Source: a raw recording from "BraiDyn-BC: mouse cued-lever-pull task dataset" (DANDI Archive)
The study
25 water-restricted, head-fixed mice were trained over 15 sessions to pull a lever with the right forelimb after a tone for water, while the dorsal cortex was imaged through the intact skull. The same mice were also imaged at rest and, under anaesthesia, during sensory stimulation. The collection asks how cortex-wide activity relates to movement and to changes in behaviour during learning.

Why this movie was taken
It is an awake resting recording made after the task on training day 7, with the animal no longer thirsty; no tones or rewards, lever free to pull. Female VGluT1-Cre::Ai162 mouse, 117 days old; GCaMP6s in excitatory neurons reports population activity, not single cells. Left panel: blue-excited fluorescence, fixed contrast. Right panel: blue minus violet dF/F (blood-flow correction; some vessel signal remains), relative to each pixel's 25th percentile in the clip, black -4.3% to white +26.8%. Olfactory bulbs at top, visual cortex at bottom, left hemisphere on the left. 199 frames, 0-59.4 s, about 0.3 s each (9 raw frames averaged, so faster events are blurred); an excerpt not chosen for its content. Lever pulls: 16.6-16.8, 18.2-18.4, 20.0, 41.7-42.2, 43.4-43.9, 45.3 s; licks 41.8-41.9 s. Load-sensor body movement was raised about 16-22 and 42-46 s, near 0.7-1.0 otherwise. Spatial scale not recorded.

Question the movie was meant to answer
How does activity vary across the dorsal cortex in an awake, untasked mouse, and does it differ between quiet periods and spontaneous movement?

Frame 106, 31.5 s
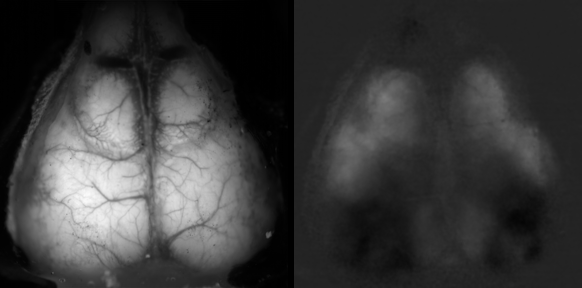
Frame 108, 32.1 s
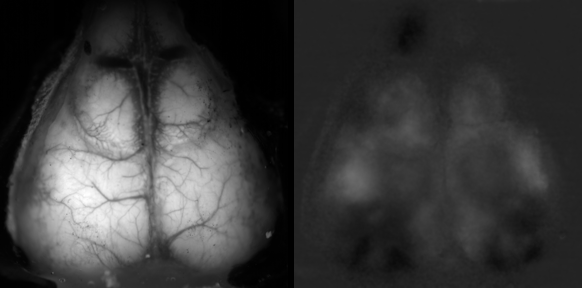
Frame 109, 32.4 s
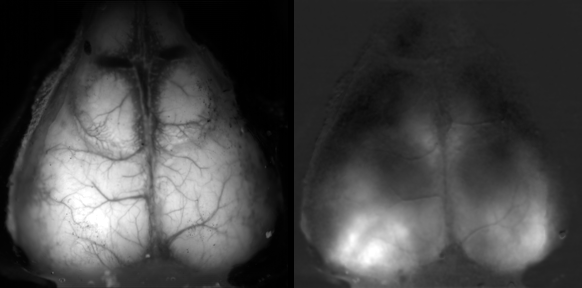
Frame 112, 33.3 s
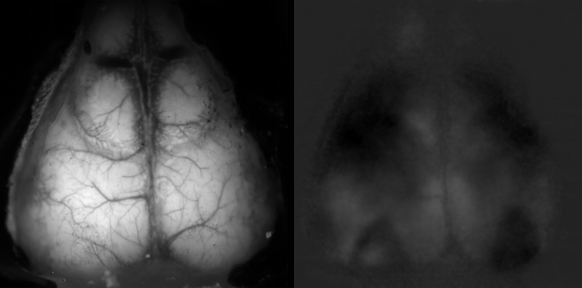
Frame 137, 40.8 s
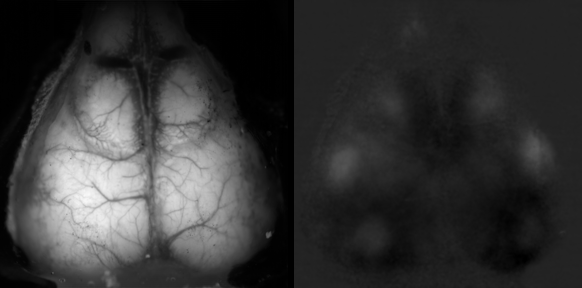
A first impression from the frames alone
A train of abrupt visual-cortex bursts at rest, most followed by an undershoot. Visual cortex jumps at about 27.0, 29.4, 32.4, 36.0-36.6 and 39.0 s, and is at or below baseline between bursts (28.8, 30.3, 33.9, 35.4, 40.5 s). My earlier measurements put the bursts at 11-22% with 2.4-3.9 s spacing, little violet change at onset, and a dip after 32.4 s that outlasts the blood inflow. Large, fast, self-terminating events confined mainly to the back of a resting cortex are not explained by the background. Guesses at the cause: gaze shifts or eyelid movements, light entering the eye, brief arousals, a slow burst-and-silence cycle, or abnormal synchrony. Interictal-like events are known in some other GCaMP6 transgenic lines, and a same-line mouse also showed repeated abrupt bursts, so the last option needs a real test.

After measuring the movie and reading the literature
Brief visual-cortex bursts in a resting mouse
In a satiated mouse sitting still in a dark box, the visual areas on both sides of the brain lit up five times within about 12 seconds; similar brief signals appear in the other five movies examined, clearly at rest in one of them, and what triggers them was not tested.

What cannot be said comes first: no eye video, pupil, LFP or full-rate trace was available, so the trigger is unknown.

What is seen is clear. During registered quiet, visual cortex of both hemispheres fires five bursts between 27 and 39 s (5 of 5 listed times). Their bilateral peaks are 13-20% dF/F, with rises of 5-21 points between frames against at most 1.7 in other quiet stretches, and widths of 0.5-0.9 s. They are in the uncorrected blue image, occupy visual cortex, and have no off-brain counterpart; violet barely moves at onset. Averaging nine raw frames blurs the bursts and hides their true width, but cannot create them. The percentile baseline, black clipping and fixed violet subtraction can, however, shape the dips; and the clip is one minute of a ten-minute session, with the train picked out afterwards.

The dip follows 4 of 5 bursts, exceeds random times in only 3 of 6 movies, and could be residual blood signal. The even spacing rests on four intervals. In #53, with 17 events, all intervals together look irregular (p = 0.96), although one long gap contributes heavily.

The same rule finds brief visual-dominant events in 5 of 5 other movies (43 events, three further mice plus two task sessions of this mouse). Only #53 shows a comparable series at rest; elsewhere movement is mixed in. That rule was made after seeing this movie and optical checks were not repeated.

Interictal-like activity deserves about 10%. In favour: rate, size, bilaterality, fairly similar maps, a Cre line affected in 1 of 5 Ai93 mice, and small frontal rises in #53. Against: published events favour antero-lateral cortex and are weak in visual cortex; these do not clearly exceed the region's own movement response, while induced V1 events far exceed visual responses.

Ordinary physiology is likelier (about 80-85%), but its source is open. The rig was dark and shielded. Saccades excite V1 without vision, but head-fixed saccades average 3.1 per minute, much rarer than these trains. Network or drowsy events are equally plausible (about 35% each). The dataset's own eye video would decide.

The source passages I read do not mention the bursts. The nearest paper opened is PMC5604087; what remains new is only the description of visual-dominant bursts in this line, seen as a resting series in 2 of 4 mice. That is modest, and easily tested.

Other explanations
1. Spontaneous network events, micro-arousals or drowsy burst-and-silence (about 35%, level with eye movement). For: resting, satiated, low periods at 33.6-35.7 and 40-41.4 s that extend weakly to anterior cortex; head-fixed mice often sleep and can do so with open eyes. Against: events of the same kind also meet the rule in task movies; undershoot exceeds random times in only 3 of 6 movies. No EEG or pupil.
2. Light entering the eye (about 12%). Against: darkness, carbon-black cement, shield, flat off-brain pixels. Excitation light reaching the retina through the head is not excluded.
3. Line-related interictal-like events (about 10%). For: >10% dF/F, brief, bilateral, rate of the published order; a high-prominence narrow group is visible here; maps are fairly similar; Slc17a7 (VGluT1)-Cre with Ai93 was affected in 1 of 5 mice, and Ai162 also carries a tTA2 amplifier (relevance inferred); frontal signal rises slightly with 15 of 17 events in #53. Against: published events favour antero-lateral cortex and are typically absent or weak in visual cortex; hemispheric balance varies; size is comparable to, not beyond, movement responses, whereas picrotoxin-induced V1 events are described as orders of magnitude above visual responses. The width criterion cannot be tested at 0.3 s.
4. Regular pacing (about 5%). For: CV 0.22 here, p = 0.01-0.05 depending on the null, but 5 post hoc events; in #53 intervals cluster at a median of 2.4 s, and dropping one 13.5 s gap lowers the CV from 0.87 to about 0.42 (my arithmetic on a check, not tested against a null). Against: with all intervals, p = 0.96 in #53 and 0.15-0.94 in the other four.
5. Motion, illumination or blood artefact for the bursts in this movie: <2%.

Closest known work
NEAREST: PMC5604087 (opened), aberrant events in GCaMP6 lines. Same: brief, >10% dF/F, bilateral widefield events at about 0.1-0.5 Hz. Differs: mainly Emx1-Cre;Ai93, antero-lateral, stereotyped, weak in visual cortex; the passages read do not list Ai162. Left as new: only the description of visual-dominant bursts in resting VGluT1-Cre::Ai162 mice.
PMC9534749 (opened): saccade responses in mouse V1 that persist after retinal block. Same: V1 activation without vision. Differs: electrophysiology, no widefield bursts.
PMC10506534 (opened): saccade-responsive neurons and saccade intervals in head-fixed mice. Differs: two-photon, screen present.
PMC5550430 (opened): induced epileptiform events in V1, widefield GCaMP. Differs: picrotoxin, far larger.
PMC7758068 (opened): head-fixed mice frequently sleep. Context only.
PMC12894671 (opened): spontaneous 5-Hz bouts in V1 and retrosplenial cortex. Differs: voltage, a frequency unresolvable here.
PMC8385384 (opened): spontaneous adult widefield GCaMP6s in the dark. Differs: visualization method; visual-only bursts not described in the passages read.

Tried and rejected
Optical artefact, drift and repeated frames: rejected for this movie, not checked in the others. Pacemaker: not supported when all intervals are used, but clustering within trains in #53 was not tested. Undershoot as a general feature: 3 of 6 movies only. Frontal fall as a consistent partner: 2 of 5 bursts, and #53 shows rises. Stereotypy: my first wording overstated variability; maps are fairly similar here. Saccade, blink, pupil, LFP and full-rate width tests: not possible on these clips. Three papers tried by id were not in the open collection. All ten searches used.

